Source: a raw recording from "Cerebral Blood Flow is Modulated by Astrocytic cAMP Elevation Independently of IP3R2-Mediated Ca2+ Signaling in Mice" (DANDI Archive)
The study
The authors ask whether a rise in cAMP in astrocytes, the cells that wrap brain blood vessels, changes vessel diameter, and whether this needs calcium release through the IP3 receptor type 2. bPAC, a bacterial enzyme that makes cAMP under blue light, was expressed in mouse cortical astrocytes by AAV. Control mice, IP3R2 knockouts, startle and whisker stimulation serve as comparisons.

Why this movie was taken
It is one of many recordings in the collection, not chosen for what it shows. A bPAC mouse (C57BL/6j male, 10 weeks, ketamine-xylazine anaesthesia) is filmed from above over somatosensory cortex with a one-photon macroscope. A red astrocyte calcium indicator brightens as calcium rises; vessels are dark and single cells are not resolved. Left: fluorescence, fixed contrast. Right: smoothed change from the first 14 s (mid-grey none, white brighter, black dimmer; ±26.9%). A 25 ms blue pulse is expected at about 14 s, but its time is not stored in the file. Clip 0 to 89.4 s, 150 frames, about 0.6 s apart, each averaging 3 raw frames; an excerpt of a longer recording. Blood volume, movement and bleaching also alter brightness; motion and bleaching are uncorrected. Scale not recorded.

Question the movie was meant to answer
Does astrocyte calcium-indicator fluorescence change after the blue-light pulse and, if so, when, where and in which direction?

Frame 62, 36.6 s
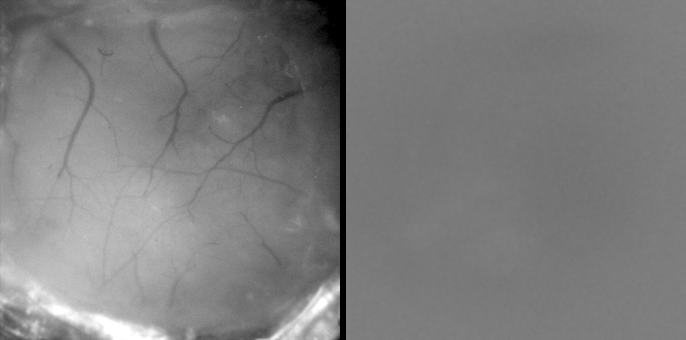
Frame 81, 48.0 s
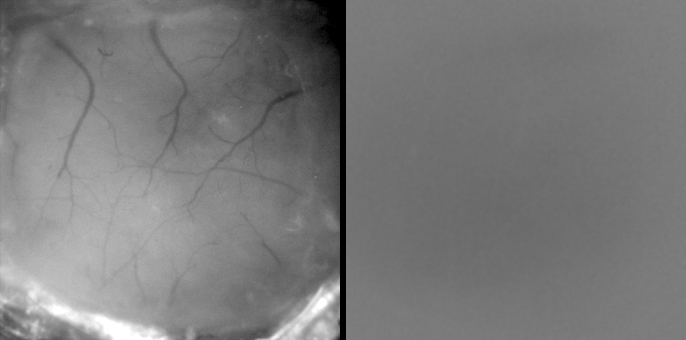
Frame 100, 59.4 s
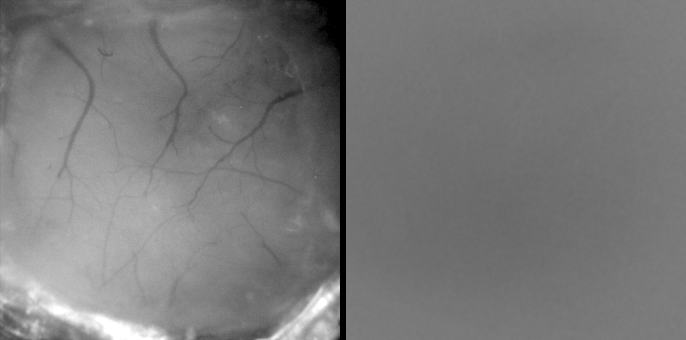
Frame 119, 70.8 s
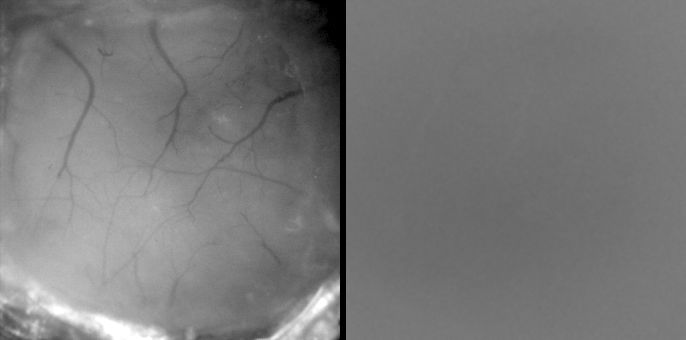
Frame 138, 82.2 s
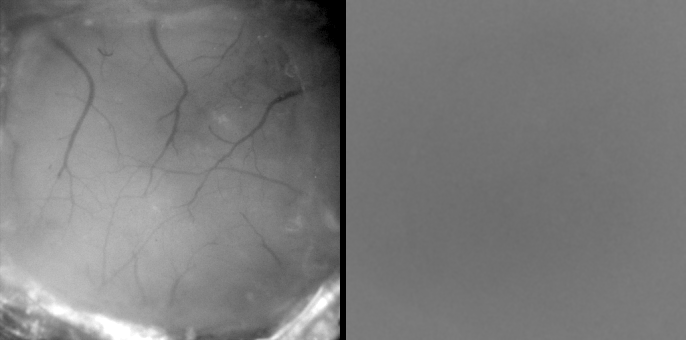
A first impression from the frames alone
A long-lasting fluorescence undershoot that ends up as a scaled negative of the calcium response map. Seen: after the transient, astrocyte fluorescence passes below its pre-pulse level and holds about 4% under at the old focus from roughly 44 s to the end, much longer than the rise itself. The earlier measurements put each region's dimming at about a seventh of its peak rise plus a small shared loss. Inference: the spatial match ties it to the response, not to uniform bleaching. Candidates are lowered resting calcium (drained stores, continued extrusion), activity-dependent indicator loss or photophysics, or small-vessel blood volume following the astrocytes. Controls that dim by 2-3% explain only a part. The background does not predict the undershoot.

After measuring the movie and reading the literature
Astrocyte calcium glow dips below rest after surge
In four of four recordings, the calcium-sensor glow of mouse brain astrocytes dropped below its starting level after a light-triggered surge, most where the surge was strongest, and this dip seems to fade while ordinary bleaching takes its place; whether calcium itself fell is untested.

The decisive tests of cause, a calcium-insensitive red fluorophore, haemoglobin imaging and IP3R2 knockouts, cannot be run here. Whether calcium itself falls is therefore untested.

What is seen is robust. After light makes cAMP in astrocytes, the indicator brightens for about 15 s and then falls below its starting level, most where it rose most. At the focus it peaks near +27%, crosses zero near 35 s and sits near -4% from about 45 s; dimming follows the peak with r=-0.99. It occurs in 4 of 4 bPAC recordings, from at least two mice, and in 0 of 2 controls. In the mouse recorded twice, the response was about twice as strong and the corrected field-wide dip about three times as large in one recording.

Two parts of the reading change. Spatial match alone does not exclude bleaching: both controls bleach most centrally, and their late maps correlate -0.84 and -0.88 with this response map. Timing and the early slope that survives correction do separate them. And the dimming is not simply held. The contrast between most and least responsive tissue shrinks in 4 of 4 responders, barely in one, and grows in 2 of 2 controls. With the mean control subtracted, main goes from -2.2% to -0.6%. So a fading dip probably meets continued bleaching.

Evidence against: uncorrected traces rise in only 2 of 4; the amount of recovery depends on which of two controls is used; and extrapolating the pre-pulse slope gives a false dip in one control as large as in the weakest responder.

On cause, lowered calcium is my leading inference (about 45%). Vessels argue against surface dilation: seven segments in main did not widen consistently, although a 5% stretch was detectable, and vessel centres dimmed less than flanks in 4 of 4, where 0.5% extra absorption would have shown. Capillary blood and oxygenation remain open, and the source title itself links cAMP to blood flow. Photophysics remains open too: related indicators photoswitch in blue light, and movie 17 recovers incompletely.

Averaging three raw frames and resizing cannot make a dip lasting tens of seconds. The view is a projection through scattering tissue, so light spreads and the map is blurred. The display clips the peak, which may cause some of the curvature. The excerpt ends at 89 s, so full recovery is unseen.

The nearest paper opened reports return to, not below, baseline (PMC6981284). The record is silent and the paper was not found; it may plot this dip. A repeatable feature of modest interest.

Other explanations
1. Blood volume or oxygenation after cAMP-driven vasodilation (about 25%). FOR: the source title says astrocyte cAMP modulates blood flow; widefield fluorescence carries blood signals (PMC12119086). AGAINST: in main, seven surface segments changed width -0.8 to +1.7% with no consistent direction, while imposed 5% stretches read 4.1-6.4%. Vessel centres dimmed less than flanks in 4 of 4 bPAC movies (ratio 0.91-0.96); an imposed extra 0.5% vessel absorption would raise it to 1.00-1.19. Capillary volume, deep arterioles and oxygenation spread evenly through tissue are untested, as is artery or vein identity.
2. Activity-dependent indicator loss or photophysics (about 20%). FOR: mApple-family red indicators photoswitch in blue light (PMC13167472; the indicator here is not named). Movie 17 is still about -4% at 78-89 s after correction. The focus was 34% dimmer in recording 19 than in 17 of this mouse, against 9% at the corner; the ratio map correlates 0.98 with 17's undershoot. Order is inferred, and ordinary bleaching with a camera pedestal could produce it. AGAINST as sole cause: the response-linked contrast shrinks; no dip in 2 of 2 controls (pulse delivery cannot be seen).
3. Bleaching scaled to expression alone (about 5% for 40-55 s). FOR: control maps resemble the response map, and most dimming by 88 s in main, 27 and 16 can be bleaching. AGAINST: steady time course in controls, and surviving early slope.
4. Movement, focus, display or processing (under 3%): drift 0.05 px or less late, present in both panels.

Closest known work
Nearest opened: PMC6981284 (keyword passages): astrocyte calcium in vivo rises and returns to basal during continuing noradrenaline-fibre stimulation while cAMP stays high. Same: transient astrocyte calcium response alongside cAMP. Different: return to, not below, baseline. Left as new: a dip below baseline graded by the local rise after a direct cAMP pulse.
PMC10487464 (passages): optogenetic Gq activation of astrocytes; calcium rise without vessel change; no undershoot in the passages.
PMC8019746 (passages): brief astrocyte Gq activation lowers NEURONAL calcium activity for up to 2 min; other cell type.
PMC7068654 (passages): astrocyte resting calcium can be lowered artificially and sets transient size; no post-transient dip.
PMC12440239 (passages): store depletion offered for decline under longer ChR2 stimulation; no below-rest dip.
PMC12119086 (passages): blood occlusion; supports rival 1.
PMC13167472 (passages): photoswitching and bleaching of red indicators; supports rival 2.
PMC4468581 (passages): ChR2 in astrocytes raises blood flow; relevant to rival 1.
PMC13355343 (passages): calcium-cAMP crosstalk in olfactory bulb astrocytes; no such dip.

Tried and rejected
Pure bleaching: rejected for 40-55 s, accepted as a large part of the late signal. Own pre-pulse-slope correction: rejected, because it gives a false dip in control 141. Surface-vessel widening: not detected in main, where a 5% stretch would be. In movie 17 fitted widths fell 1-2% on several segments while contrast changed; no constriction claimed. Vessel v4 at the focus gave unstable fits and was dropped after seeing them (its fitted width at 42-54 s was -1.8%, not wider). In movie 27 the vessel-centre to flank ratio was not the same for rise and dip (1.029, interval 0.958-1.113, against 0.912); the clipped display makes the rise unreliable there, and the difference is opposite to extra vessel absorption. Uniform illumination change between 17 and 19: not decisive with an unknown pedestal. Recovery time constants vary 16 to 40 s in main with the control used, so none is claimed.

